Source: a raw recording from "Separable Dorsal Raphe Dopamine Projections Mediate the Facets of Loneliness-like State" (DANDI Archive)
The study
The authors image central amygdala neurons with a head-mounted one-photon miniature microscope in freely moving DAT-Cre mice, and ask how dorsal raphe dopamine input and 24 h of social isolation affect the way these neurons represent social and non-social stimuli.

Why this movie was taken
It is one of many sessions compared across group-housed, red light on or off, and isolated conditions, with ChrimsonR or tdTomato control in the dopamine neurons. Here: male C399, intermediate rank, ChrimsonR, group-housed, red light off. Neurons express GCaMP7f (brighter when active), seen through an implanted GRIN lens. A session is 5 min of three-chamber exploration, then 10 min with a juvenile mouse and a new object under cups. The clip starts 7.1 min into the recording, by protocol in the second phase; approach times are not given. Left: spatially band-pass filtered, motion-corrected fluorescence. Right: each pixel minus its 25th percentile in the clip, smoothed. 200 frames, 59.7 s, about 0.3 s per frame (6 raw frames averaged), so fast events are blurred. An outer ring is the lens rim, which can flicker with motion; dark halos round active cells come from the filter. No scale; bleaching uncorrected. The clip was not chosen for its content and may be uneventful.

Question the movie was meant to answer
Do central amygdala neurons change activity while the mouse explores with a juvenile and an object present, and if so where and when?

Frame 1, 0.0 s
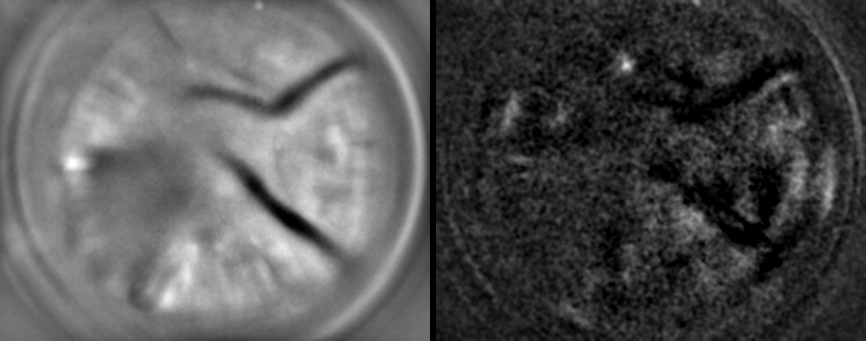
The central amygdala is a largely GABAergic nucleus whose neurons inhibit one another and their downstream targets, helping turn salient events, social ones included, into behavioural and autonomic responses. Dorsal raphe dopamine axons modulate it. ChrimsonR sits in those dopamine neurons, but with the red light off they are not being driven, so any activity here arises without optical stimulation. When a neuron fires, calcium enters through voltage-gated channels and GCaMP7f brightens, then fades as the calcium is cleared. The session tests which neurons change while this group-housed mouse has a juvenile and an object available.

At the start, few neurons stand clearly above their own low baseline. The best candidate is one compact, soma-like spot above the branched vessel, raised in the baseline-subtracted view. The brightest body, near the lens edge opposite the vessels, barely appears there, so its fluorescence is mostly steady, perhaps from high GCaMP expression or resting calcium rather than a current burst. Blood vessels cross the field as dark branches because haemoglobin absorbs the light. In the close-up, the bands curving along the rim and the dark strip along the lower vessel are more likely tissue displacement or out-of-focus signal than single neurons. No approach times are given, so the candidate cell cannot be tied to the juvenile or object.

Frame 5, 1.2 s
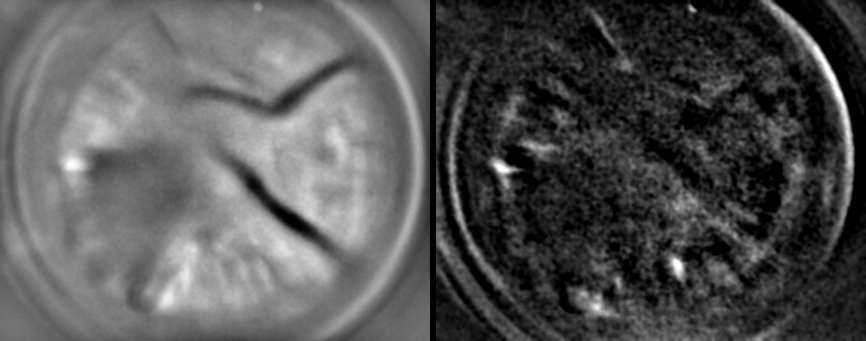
The mouse's brain probably shifted against the lens between 0.6 and 0.9 s, as happens when the animal moves its head, and this accounts for most of the change. The lens rim, the thin vessel and the edges of already bright tissue all brighten together, while the dark traces along the large vessels weaken. Neurons inhibiting or exciting one another would not alter the rim or vessels. The bright body near the lens edge rises as a sharp-edged streak beside a dark patch, so displacement explains it better than firing.

One possible exception is a compact, soma-sized spot below the lower vessel, absent at 0.3 s, at most a trace at 0.6 s and clear at 0.9 and 1.2 s. A neuron there may have begun a calcium rise, though its onset coincides with the shift, so persistence afterwards is the test. The earlier candidate above the branched vessel dims smoothly, keeping about 60% of its starting contrast at 1.2 s. Because the fade begins before the shift and runs on through it, calcium clearance after firing is a better reading than displacement.

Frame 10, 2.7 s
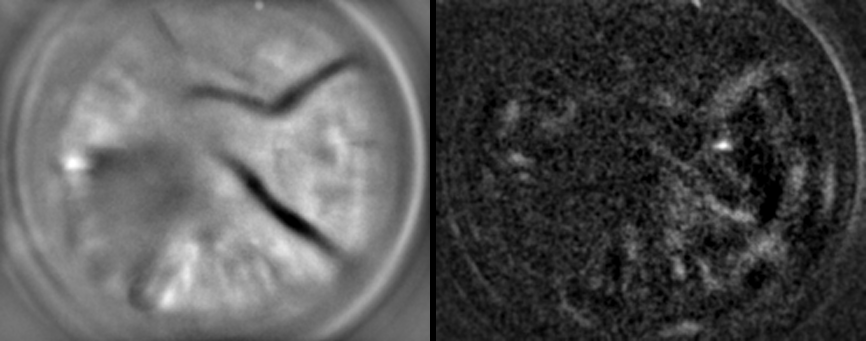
Another neuron probably fires at the end of this interval: a compact, soma-sized spot appears between the two large vessels at 2.7 s, with at most a trace there at 2.4 s. A jump within one averaged frame fits a short burst letting calcium in. The rim and vessel edges brighten slightly at the same time, so a small shift could contribute, and persistence is again the test.

The earlier candidate below the lower vessel has largely passed that test. The rim and the bright body near the lens edge drop back together by 1.8 s, supporting displacement for both, yet this spot stays up through 2.1 s and is faint by 2.7 s. A quick rise and a decline over a second or more suit calcium being cleared after a brief burst. The neuron above the branched vessel meanwhile keeps fading, to about a quarter of its starting signal by 2.7 s, with no jump when the tissue settles.

So activity looks sparse and staggered, in single cells rather than across the population. One cell fading before another rises does not show inhibition between them.

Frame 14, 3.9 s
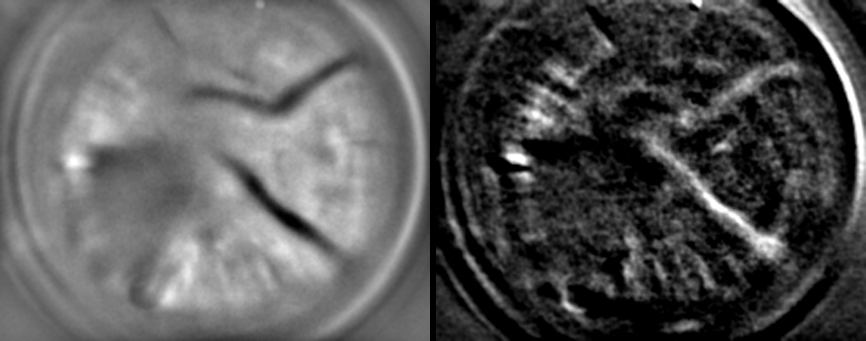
The neuron between the two large vessels peaks and begins to recover from a calcium transient, which supports the earlier reading of a burst. Its soma-sized spot is brightest and roundest at 3.0 s, when the rim and vessel edges are quiet, so displacement is a poor explanation for the peak. It falls to about 85% of that peak by 3.3 s and 60% by 3.9 s, while holding its place. A rise within one or two averaged frames and a fall over a couple of seconds suit a short burst, followed by calcium being pumped out or sequestered.

From 3.3 s the brain probably shifts against the lens again, and the shift builds through 3.9 s. The rim, both large vessels and the edges of the bright body change together, and parallel streaks appear in the tissue beside that body. Narrowing of the vessels could lighten them, but would not move the rim. The streaks are therefore not good evidence of neurons firing together. A small spot just below the branched vessel rises at 3.6 s and holds at 3.9 s; a neuron may be starting to fire there, but the shift makes it tentative.

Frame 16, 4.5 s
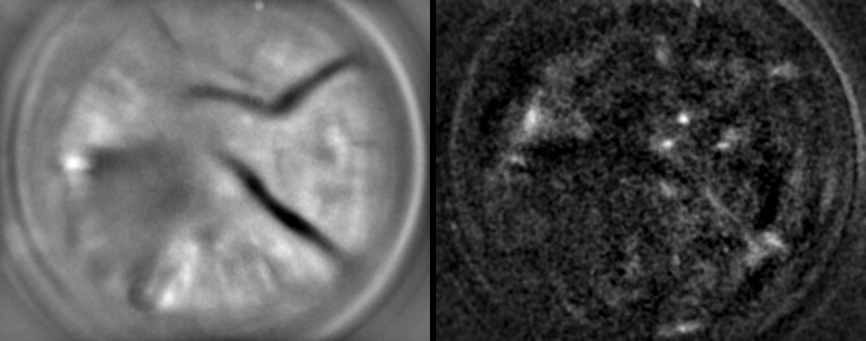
The tissue settles back against the lens by 4.2 s: the rim, both large vessels and the parallel streaks fall together, confirming displacement for the streaks. With that shift gone, two more neurons probably become active between the large vessels. One soma-sized spot just below the branched vessel, already visible at 3.9 s, stands alone at 4.2 s and is sharper at 4.5 s, so calcium is probably still entering faster than it is cleared. A second, near the inner end of the lower vessel, appears only at 4.5 s while the rim is quiet, which favours a new burst over motion.

A third spot, farther toward the lens edge, is the neuron that peaked at 3.0 s. It stays in the same place at less than half its peak, so its calcium is still being cleared; the ragged outline suggests neuropil or residual displacement beside it.

A broader glow persists near the steady bright body; out-of-focus activity or residual displacement could produce it. The two near-coincident rises might reflect shared input, but two cells cannot show that, nor link them to the juvenile or object.

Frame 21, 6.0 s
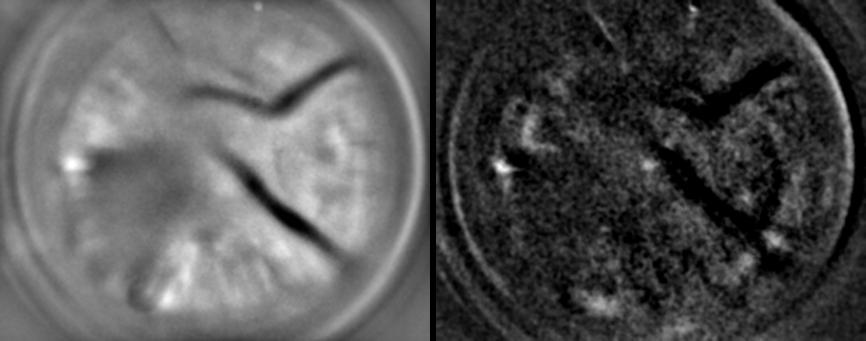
Two neurons between the large vessels pass through brief, overlapping calcium transients. Both spots are compact and bright at 4.8 s, dim from 5.1 s, and are down to about a third of their peaks by 6.0 s, when neither stands out. The second, new at 4.5 s, is sharpest at 4.8 s, which strengthens the case for a burst. Their decay over about a second fits calcium clearance after firing stops, though late tissue movement may exaggerate it. Shared input is possible, but one paired event cannot show it. The neuron that fired at 3.0 s, farther toward the lens edge, finishes its decay over the same seconds.

The brain probably shifts again: the rim and the steady bright body brighten from 5.1 s. The large vessels first lighten along their edges, then darken at 5.7 to 6.0 s while the rim holds steady. A focus change probably explains this, but added blood volume could contribute. A small spot at the lower vessel's inner end becomes clear during that darkening, so it is only a tentative new neuron. A softer patch near the lower rim persists from 4.8 s and could be out-of-focus activity or displacement.

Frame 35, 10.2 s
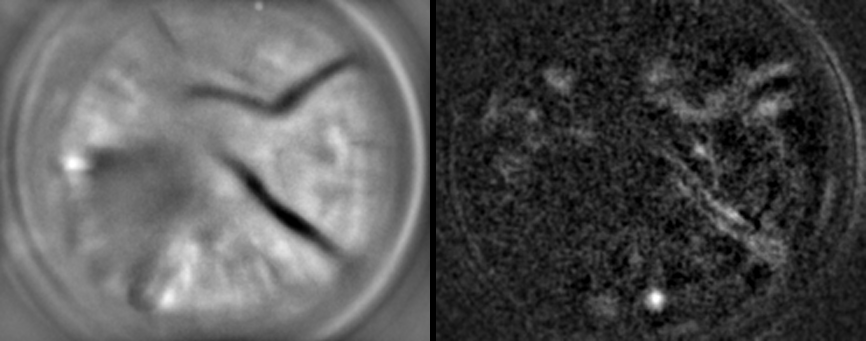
A neuron toward the lower lens rim probably fires a strong burst at the end of this interval. Its round, soma-sized GCaMP7f spot is absent at 9.6 s and the brightest feature at 10.2 s. The rim stays weak, so motion explains it poorly, although the large vessels' edges brighten at 10.2 s. Its decay will be the test.

A smaller neuron between the large vessels is probably active from 9.6 s, staying compact at 10.2 s. Softer patches beside the branched vessel and above the steady bright body outlast the rim signal, so slower or out-of-focus activity is plausible there.

Both large vessels darken most at 6.6 s and largely recover by 8.1 s while the rim stays bright, so rim displacement alone does not explain them; a focus change or transient blood-volume rise could. The tentative neuron at the lower vessel's inner end fades with that darkening, weakening its case. The older lower-rim patch and bright body's edge fade as the rim settles, favouring displacement.

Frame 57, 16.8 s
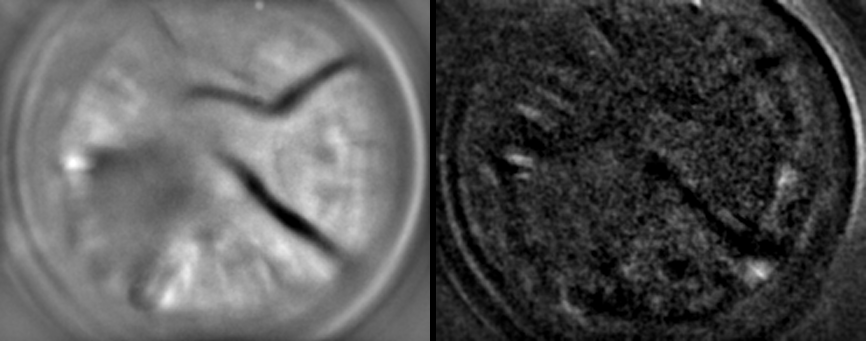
The neuron toward the lower lens rim passes the decay test. Its soma-sized spot is brightest near 11.1 s, dimmer at 12.3 s, faint at 13.5 s and lost by 16.8 s, holding its place while nearby vessel signals reverse. This decline, slower than in earlier cells, suits a stronger burst or some continued firing as calcium is cleared. The smaller neuron between the large vessels fades sooner.

Another neuron, against the lower vessel on the side facing the branched vessel, probably fires at 12.0 s. Its spot jumps up within two averaged frames, then fades smoothly over the next 3 s. The vessel darkens at onset and may give the spot its elongated shape, but the fade continues after the vessel recovers by 12.9 s, which favours calcium clearance over an edge effect.

A patch near the rim between the vessels emerges around 12.3 to 13.5 s and persists, becoming more compact. Slow or out-of-focus activity is possible, but its early arc along the rim also suits displacement.

Beside the lower vessel's outer end, a spot brightens steadily from about 15 s. A neuron may be filling with calcium there, though the vessel darkens again over the same seconds. At 16.8 s the rim and the streaks by the steady bright body intensify together, so the brain probably shifts again.

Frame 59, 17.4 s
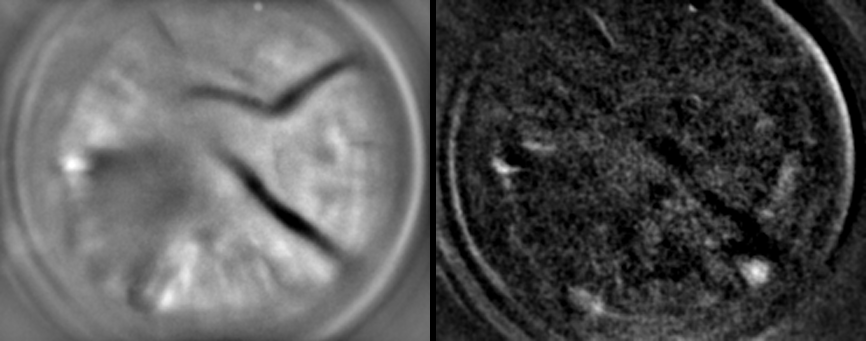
A neuron beside the outer end of the lower vessel is probably active throughout this interval, so the doubt about it at 16.8 s now eases. Its soma-sized GCaMP7f spot remains at 17.1 s, when the rim and streaks are nearly silent, and is rounder and brighter at 17.4 s, as if calcium is still entering at least as fast as it is cleared. The adjoining vessel stays dark, so a focus or blood-volume change could still shape the spot's edge.

The brain probably swings back and past its resting position: the rim's bright and dark edges swap sides between 16.8 and 17.4 s. The streaks by the steady bright body vanish and return in a new form with it, so they are displacement. The new spot at the lower edge appears only with this second shift and needs to outlast it.

The patch near the rim between the vessels also survives the quiet frame, favouring slow or out-of-focus activity, but it becomes elongated and dimmer by 17.4 s.

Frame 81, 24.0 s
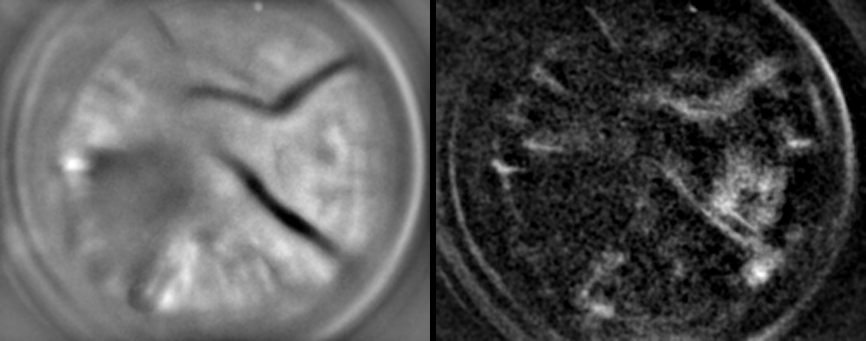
The neuron beside the outer end of the lower vessel goes through a slow rise and fall: its GCaMP7f spot keeps brightening until about 20 s, then dims gradually to roughly three-quarters of that peak by 24.0 s, holding its place. Earlier transients rose within a frame or two and faded within one to a few seconds, so prolonged firing that builds and then tapers is more likely than slow clearance of one burst; slow focus drift is a weaker alternative.

A neuron below the lower vessel behaves differently: a compact spot appears at 20.4 s, peaks at 20.7 s and is weak by 21.9 s, leaving about a third by 24.0 s, as after a brief burst. It lies in the same place, with the same tilted shape, as the spot at 0.9 to 2.1 s, so it is probably the same cell firing a second time. This also supports firing rather than displacement for the first event.

Between the large vessels, a glow wider than one soma emerges by 19.5 s and strengthens gradually. It persists whether the lower vessel's edge is dark (22.8 s) or bright (21.9 s), so vessel changes alone explain it poorly. Several out-of-focus neurons or neuropil are plausible, but slow focus drift remains possible.

At 24.0 s both vessels' edges brighten and new streaks appear, so another tissue shift probably exaggerates that frame.

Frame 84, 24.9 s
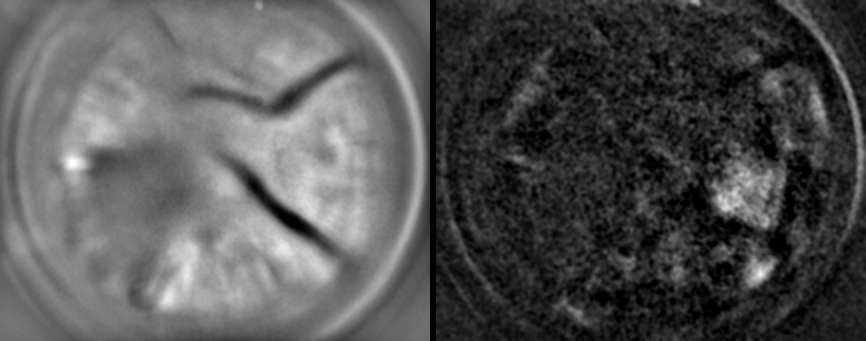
The tissue settles back against the lens by 24.6 s: the rim, the vessel edges and the streaks by the steady bright body all fade together, supporting displacement for them. The short streak near the rim between the vessels, lost by 24.3 s, was probably part of the same shift.

The neuron beside the outer end of the lower vessel stays bright in that quiet frame, which strengthens the case for continued firing. By 24.9 s its spot is more elongated as the rim brightens again, so that change of shape may be motion.

The broad glow between the vessels also survives, so slow population or neuropil activity remains plausible. However, its outer border is straight and abrupt, whereas out-of-focus fluorescence should fade gradually; local displacement or uneven motion correction may therefore shape it, and I would now hold the multi-neuron reading more loosely. The faint arc beyond the branched vessel's outer end follows the rim and is not convincing firing.

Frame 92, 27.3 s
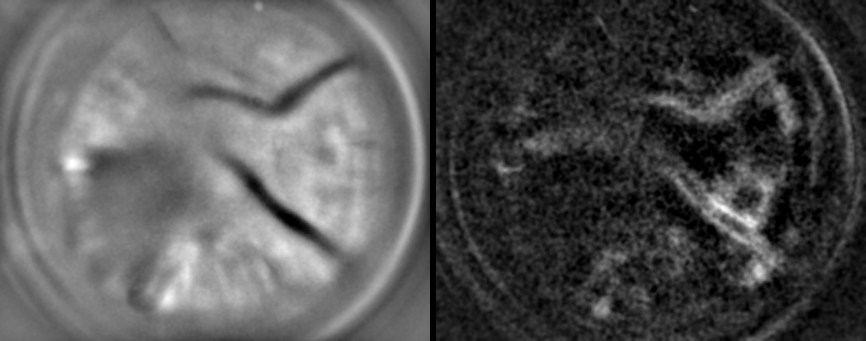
A neuron at the vessel-side edge of the broad glow probably fires a burst at 25.5 s, at the spot beside the lower vessel that flared at 12.0 s, so it may be the same cell firing again. Its GCaMP7f signal jumps between 25.2 and 25.5 s, peaks at 26.1 s while the lower vessel's edges are quiet, and keeps its place although the branched vessel's signal reverses. It has dropped clearly by 26.7 s, as calcium is cleared, before the brightening vessel edge overlaps it at 27.0 s.

The glow dims unevenly around a soma-sized dark hole. A cell there may have fallen silent, but the filter's halo beside the bright spot could produce the same hole, so this is not evidence of inhibition.

From 27.0 s, both edges of the lower vessel brighten while its core stays dark. Sideways displacement should brighten one edge and darken the other, so vessel narrowing or a focus change fits better. The outer-end neuron continues its slow decline through 26.4 s, consistent with firing that tapers, before vessel signal overlaps it. A small spot near the lower rim at 27.0 to 27.3 s is only a tentative new neuron.

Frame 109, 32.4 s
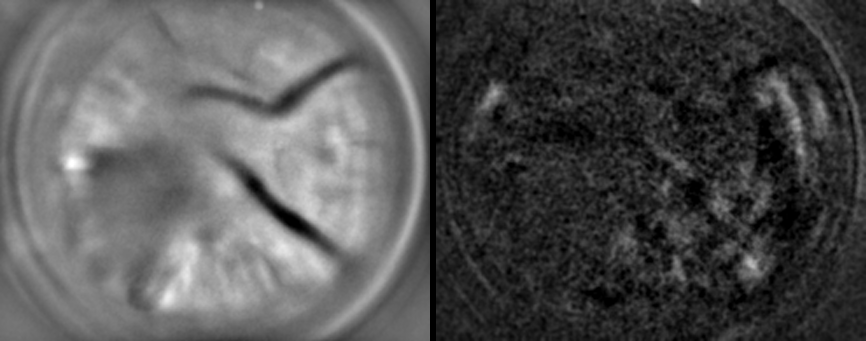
A neuron below the lower vessel fires the clearest burst of this interval. Its compact GCaMP7f spot is nearly absent at 28.2 s, intense at 29.1 to 30.0 s, dimmer by 30.6 s and faint by 32.4 s. It has the same place and tilted shape as the spot at 0.9 s and again at 20.4 s, so one cell has probably now fired three times. It stays put while rim and vessel signals change, so calcium entry followed by clearance explains it better than displacement.

The neuron beside the outer end of the lower vessel is distinct at 28.2 s and more weakly at 32.4 s, both times with the vessel edges quiet. A slow decline continues, as when prolonged firing tapers off, though slow focus drift could contribute.

The glow around the dark hole survives the quiet vessels at 28.2 s, then fades substantially by 32.4 s, as slow activity subsiding would, but the strong rim shift at 31.5 s obscures its course. Both large vessels lighten again from 29.1 s and recover by 32.4 s; focus or blood volume could do this. The tentative lower-rim neuron becomes a streak at 28.2 s and disappears, favouring displacement. A patch above the steady bright body at 32.4 s needs to persist.

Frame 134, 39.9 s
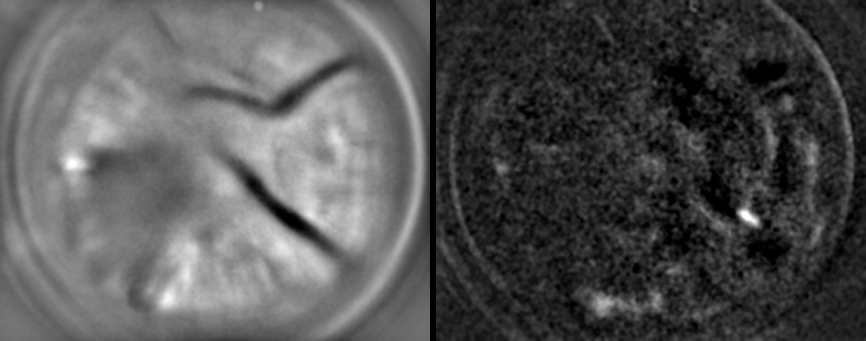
A neuron beside the lower vessel, on the side facing the branched vessel, probably fires strongly at the end of this interval. Its GCaMP7f spot is absent at 37.5 s, clear by 38.4 to 38.7 s and intense at 39.9 s, while the rim is weaker than at 36.0 to 37.5 s. It lies where spots flared at 12.0 and 25.5 s, so the same cell has probably fired again. Its elongation and dark flanks suggest that the filter or vessel change also shapes it, so decay is the test.

The neuron between the vessels that fired at 3.0 s fires again, in the same place, at 33.3 to 33.6 s and is weak by 34.8 s. The lower-rim neuron that fired at 10 to 13 s does the same by 37.8 s. A second spot beside it rises too, but it lies where the rim edge often brightens with displacement and a dim band joins them, so it is less secure.

The outer-end neuron's slow decline ends, with little signal by 38.7 s. The patch near the branched vessel's outer end rises by 35.7 s, then fades smoothly over several seconds without following the rim, so slow or out-of-focus activity is plausible there. The patch by the steady bright body still favours displacement. Both vessels lighten at 33.6 s, then darken by 39.9 s; focus or blood volume remains plausible.

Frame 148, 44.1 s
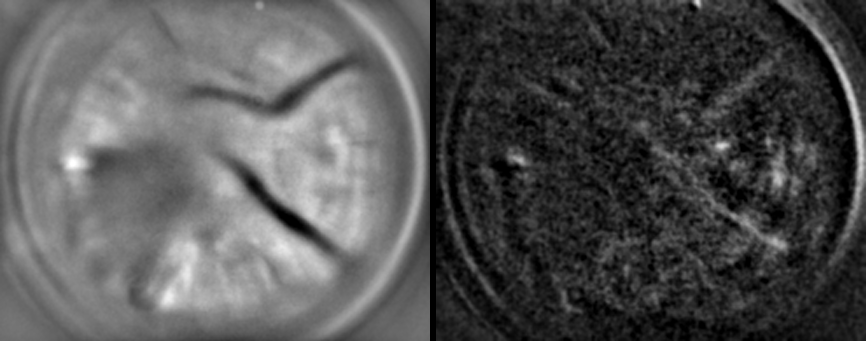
The neuron beside the lower vessel passes the decay test, so a strong burst followed by calcium clearance is now the better reading. Its GCaMP7f spot is still bright at 40.5 s, smaller and dimmer at 41.4 s, and faint by 42.0 s. Both vessels darken most at 40.5 s and recover by 41.4 s, so focus or blood volume probably sharpened its elongated shape. The lower-rim neuron and the spot beside it fade over several seconds, leaving little by 43.5 s, which suits firing that tapers off.

Two neurons between the vessels that fired early in the clip fire again. The one just below the branched vessel, last bright at 4.5 s, jumps up at 42.3 s and has halved about a second later. The one that fired at 3.0 and 33.6 s reappears in the same place at 44.1 s; the rim and one edge of the lower vessel brighten simultaneously, but its return to an established site favours a burst over displacement.

A glow broader than one soma strengthens near the rim between the vessels by 41.4 s, then contracts around a compact core that outlasts the weaker rim at 43.5 s. One neuron within slower or out-of-focus activity is plausible, although the straight dark strip dividing the glow suggests displacement also shapes it.

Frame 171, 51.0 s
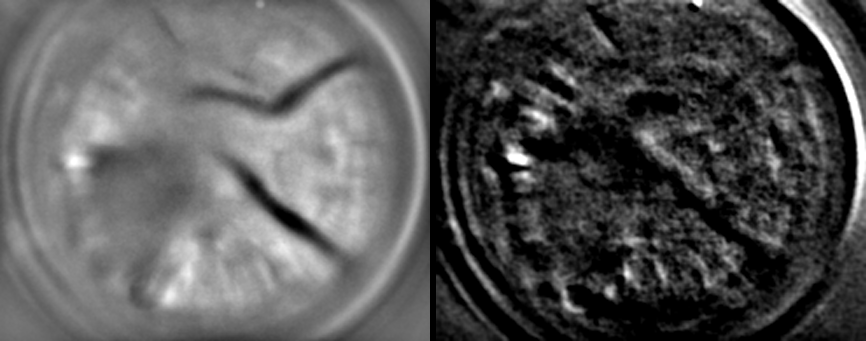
Several single neurons fire within about a second before a large tissue shift ends the readable part of this interval. Between the vessels, the cell that fired at 44.1 s is fading at 45.3 s when two known neighbours light up: one near the lower vessel's inner end, last bright at 4.8 s, peaks at 45.6 s, and one between them, last bright around 10 s, peaks at 45.9 s. The cell against the lower vessel also flares again at 45.6 s. All are weaker by 46.8 s. Both vessels darken at 45.6 s while the rim stays modest, so focus or blood volume may sharpen them, but similar darkening at 47.4 s reveals no such spots. Their clustering could reflect shared input, which one episode cannot establish.

A spot above the steady bright body is compact at 46.5 s and fainter by 47.4 s; it has the same tilted shape as streaks that accompanied the shift at 16.8 s, so firing there is uncertain. The glow nearer the rim fades to a faint streak by 47.4 s.

Small spots above the branched vessel and near the lower rim appear at 48.6 s but do not last. A rounder one at the lower vessel's inner end at 49.8 s is a tentative burst. By 51.0 s the rim, vessels and streaks across the field change together: the brain has probably shifted strongly, so this is not population firing.

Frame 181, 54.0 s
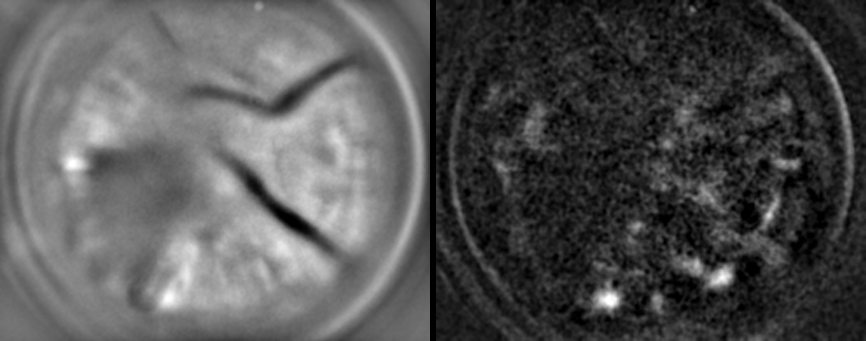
Several neurons near the lower rim become active together, the most widespread lower-rim activity so far. Two neighbouring soma-sized GCaMP7f spots are present at 51.6 s once the earlier shift has settled. One lies where a neuron fired at 10 s and 38 s, so it is probably the same cell; the other is roughly half a soma's width from the second spot seen at 38 s, so its identity is uncertain. The familiar cell peaks at 52.2 s and fades, while its partner strengthens until about 53.5 s and stays bright at 54.0 s, as if calcium entry is prolonged. A third neuron, below the outer part of the lower vessel, is clear by 52.5 s and brightest at 54.0 s, with a weaker neighbour. All hold their places as the rim strengthens and weakens, so displacement explains them poorly. Their overlap could reflect shared input, but their unequal courses suggest each cell's firing differs.

Near the rim between the vessels, a straight, sharp-ended streak appears at 51.9 s and weakens by 54.0 s; its shape suits displacement or a correction artefact better than a soma. A curved streak beside the lower vessel's outer end persists to 54.0 s, so slow activity there is possible. The lower vessel darkens as the rim brightens, favouring movement or focus over blood volume.

